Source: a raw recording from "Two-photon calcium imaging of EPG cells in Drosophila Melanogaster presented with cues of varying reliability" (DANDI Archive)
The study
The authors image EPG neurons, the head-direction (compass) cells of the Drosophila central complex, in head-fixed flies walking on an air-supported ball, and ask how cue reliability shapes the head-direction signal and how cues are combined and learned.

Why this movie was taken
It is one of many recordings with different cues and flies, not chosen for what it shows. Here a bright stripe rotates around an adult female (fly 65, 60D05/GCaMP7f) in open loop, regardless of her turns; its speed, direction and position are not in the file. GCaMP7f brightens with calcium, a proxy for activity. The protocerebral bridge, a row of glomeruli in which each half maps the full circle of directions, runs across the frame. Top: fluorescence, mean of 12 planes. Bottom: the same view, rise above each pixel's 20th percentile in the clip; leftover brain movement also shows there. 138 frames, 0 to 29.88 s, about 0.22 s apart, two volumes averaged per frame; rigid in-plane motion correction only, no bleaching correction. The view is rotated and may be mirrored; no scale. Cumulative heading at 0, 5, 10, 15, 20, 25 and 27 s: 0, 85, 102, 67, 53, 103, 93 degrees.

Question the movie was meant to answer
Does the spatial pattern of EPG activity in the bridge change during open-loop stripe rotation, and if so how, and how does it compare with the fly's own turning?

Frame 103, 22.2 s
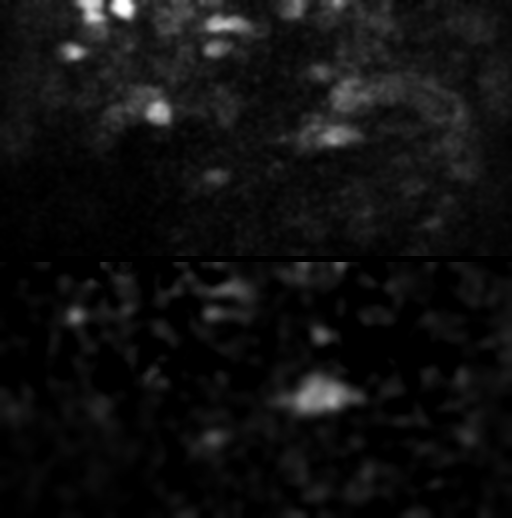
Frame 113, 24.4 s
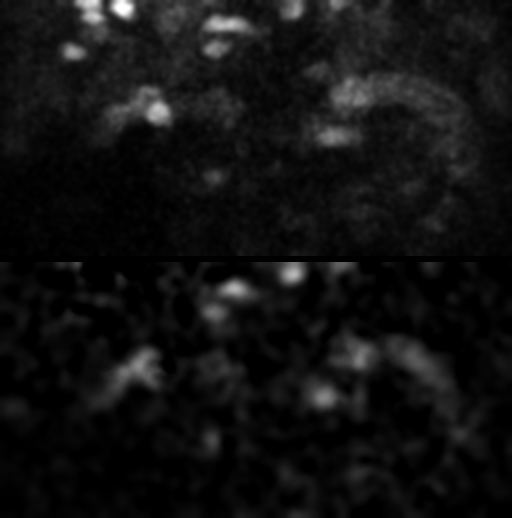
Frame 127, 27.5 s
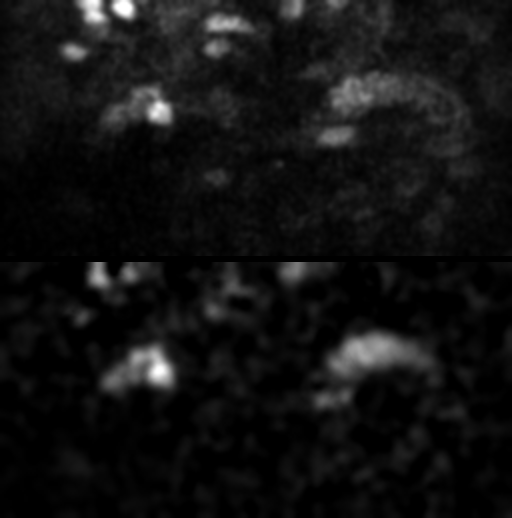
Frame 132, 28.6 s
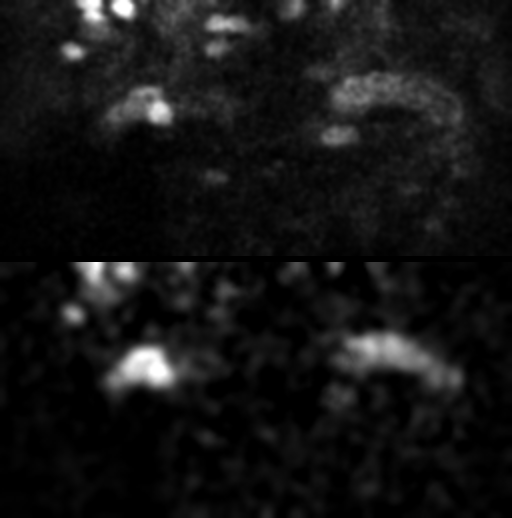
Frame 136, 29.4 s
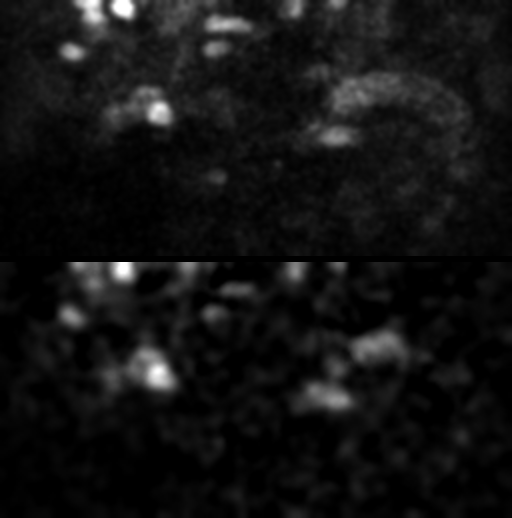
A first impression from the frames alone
EPG activity splits across several sites while heading is almost constant, then settles far from where that activity began. Seen: from 24.4 to 27.3 s calcium is shared between tip, crest, lateral arm and far lateral end. At 25.5 s several weak patches coexist and no single peak dominates. The far lateral patch is still visible at 26.4 s, and at 27.3 s when the crest has already recovered. A compact crest pair is back by 27.5 s. Sampled heading stays at 93-103 degrees from 24 to 27 s. The tip plus far-lateral state went with about 150 degrees at 22-23 s, yet it partly recurs at about 100 degrees. Established: a ring attractor with broad inhibition should hold one bump. Inference: a conflicting stripe input may compete with the internal estimate and then lose or reset it, so the bump-to-heading offset would be re-chosen through a weak, multi-peaked state. Low drive with slow calcium decay could look similar.

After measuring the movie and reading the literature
Compass signal briefly splits, then jumps half-way round
In one event in one fly watching a stripe that circled regardless of her turns, compass neurons were active at two roughly opposite directions for about a second, fell back to one, and settled at the other within about four seconds; why is untested.

The main test could not be run: stripe position is not in the file, so the cause of this event is untested. What follows is one event in one fly.

EPG neurons carry the fly's sense of direction as one bump on a ring, copied in each half of the protocerebral bridge. The first reader saw the bump break into four places between 24.4 and 27.3 s while heading barely changed. By anatomy the medial tip and far lateral end of a half are neighbours on the ring, so they form one bump across the seam of the map. They covary here (r=0.53), though across nine halves measured the correlation is positive in six and negative in three. The two crest patches are copies of one bump (r=0.94). That leaves two roughly opposed sites.

Both are above noise at 24.4-25.5 s (tip 0.41±0.02, crest 0.34±0.03, far 0.35±0.06; in-plane shift under half an enlarged pixel). The state is interrupted: seam alone at 25.7-26.2 s, mixed again, crest alone from 28.1 s. Total activity is not reduced (0.206 against 0.192); only the peak is. Against a two-bump reading, two-bump fits win in 3 of 15 frames, no more than in the clip at large, and only one half shows both sites.

Could processing produce it? Averaging two volumes per frame can merge fast alternation, and the indicator is slow; a switching model fits coarsely but leaves rms 0.18-0.27. The mean over 12 planes hides depth movement. The 20th-percentile baseline lifts noise slightly above zero. The 30 s excerpt lacks what came after, and heading is absent beyond 27 s.

She had turned back 57 degrees just before, and crest against tip follows heading over the clip (r=-0.62), so her own turning probably contributes. Low vector length occurs in five of five open-loop movies (15-39% of frames) and in 1% of the single closed-loop one, a comparison of different flies. In fly 66 the pattern moves while heading is flat, but a second spell came during turning. The 0.52 Hz rhythm that might betray the stripe is not robust. Competition with the stripe is thus favoured at about 50%. The reset claim is unsupported: mixed spells recur and activity is heading back to the tip at the end.

The source fits one bump per time point and drops poor fits; its Extended Data Fig. 7 was unseen. The nearest paper opened, in mice, found continuous resets without secondary bumps. Fly papers on bump jumps could not be opened and may already show this. I score it a new case of a known kind.

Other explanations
(a) One bump alternating between the sites faster than a frame, or slow indicator decay: about 22%. For: two volumes averaged per frame; a switching model catches the sequence (switches near 24.2, 24.9, 26.4 s) and improves with slower decay (SSE 2.92, 1.93, 1.50 at 0.4, 0.7, 1.0 s; total variance 4.91). Against: residual rms 0.18-0.27; fastest observed drops imply about 0.4-0.5 s decay for tip and crest. The model used at most three switches on a coarse grid, so it is not a full exclusion.
(b) The fly's own turning as main cause: about 13%. For: crest minus tip follows heading, r=-0.62 at zero lag, and she turned back 57 deg just before. Against: split and settling follow after heading levelled; correlation is near 0 at 1.7 s lag.
(c) One broad or travelling bump: about 9%. For: one-bump fits pass in 9 of 15 frames. Against: crest falls to 0.05 at 25.7-26.2 s between two mixed spells.
(d) Reduced drive: about 3%. For: in fly 66 peak activity rises with turning speed (rho 0.49 and 0.47, p 0.01 and 0.02), so drive can matter. Against: total activity here is not reduced, and in this movie peak is unrelated to speed (rho 0.10, p 0.64).
(e) Movement in depth: about 3%. In-plane excluded; depth not testable from the plane mean.

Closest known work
Nearest opened: PMC10060160 (mouse thalamic head-direction cells). Landmark shifts change network gain, which relates to reset speed, and resets are a continuous rotation without secondary bumps. Same: realignment under a moved visual cue. Differs: fly, and here two opposed sites with total activity kept. What is left as new: one fly event of relocation through two-site activity, cause unknown.
PMC12321575 (opened; source): same cells, cue conflict and bump width, single-bump fits.
PMC5440168 (opened): one EPG bump per bridge half; states that cue jumps can reset the bump, citing Seelig & Jayaraman 2015 and Kim et al. 2017.
PMC12724720 (opened): no split-bump passage found.
PMC9584540 (seen in search only): theory of several bumps.
PMC4704792 and PMC7753972 could not be opened. From memory, a lead only: Seelig & Jayaraman 2015 and Kim et al. 2017 report bump jumps and transient coexistence of old and new bumps in flies, which would make this known.

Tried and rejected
Unwrapped vector phase as a bump track: slips whole turns when vector length is low. Stripe-locked rhythm near 0.52 Hz: in crest, tip and left crest, not in background, but not robust. Turning speed against vector length: no significant relation in any open-loop movie, though peak activity follows speed in fly 66. Heading offset (0.23-0.32) or constant stripe speed (0.59 at 15 deg/s, below any speed used) as a summary: not used. Two-bump against one-bump fits: wins of 6-48% across movies, no excess in this window, so not discriminating. Ends-as-neighbours correlation: positive in 6 of 9 halves only. Cell bodies at the top edge: too near the border and slow.

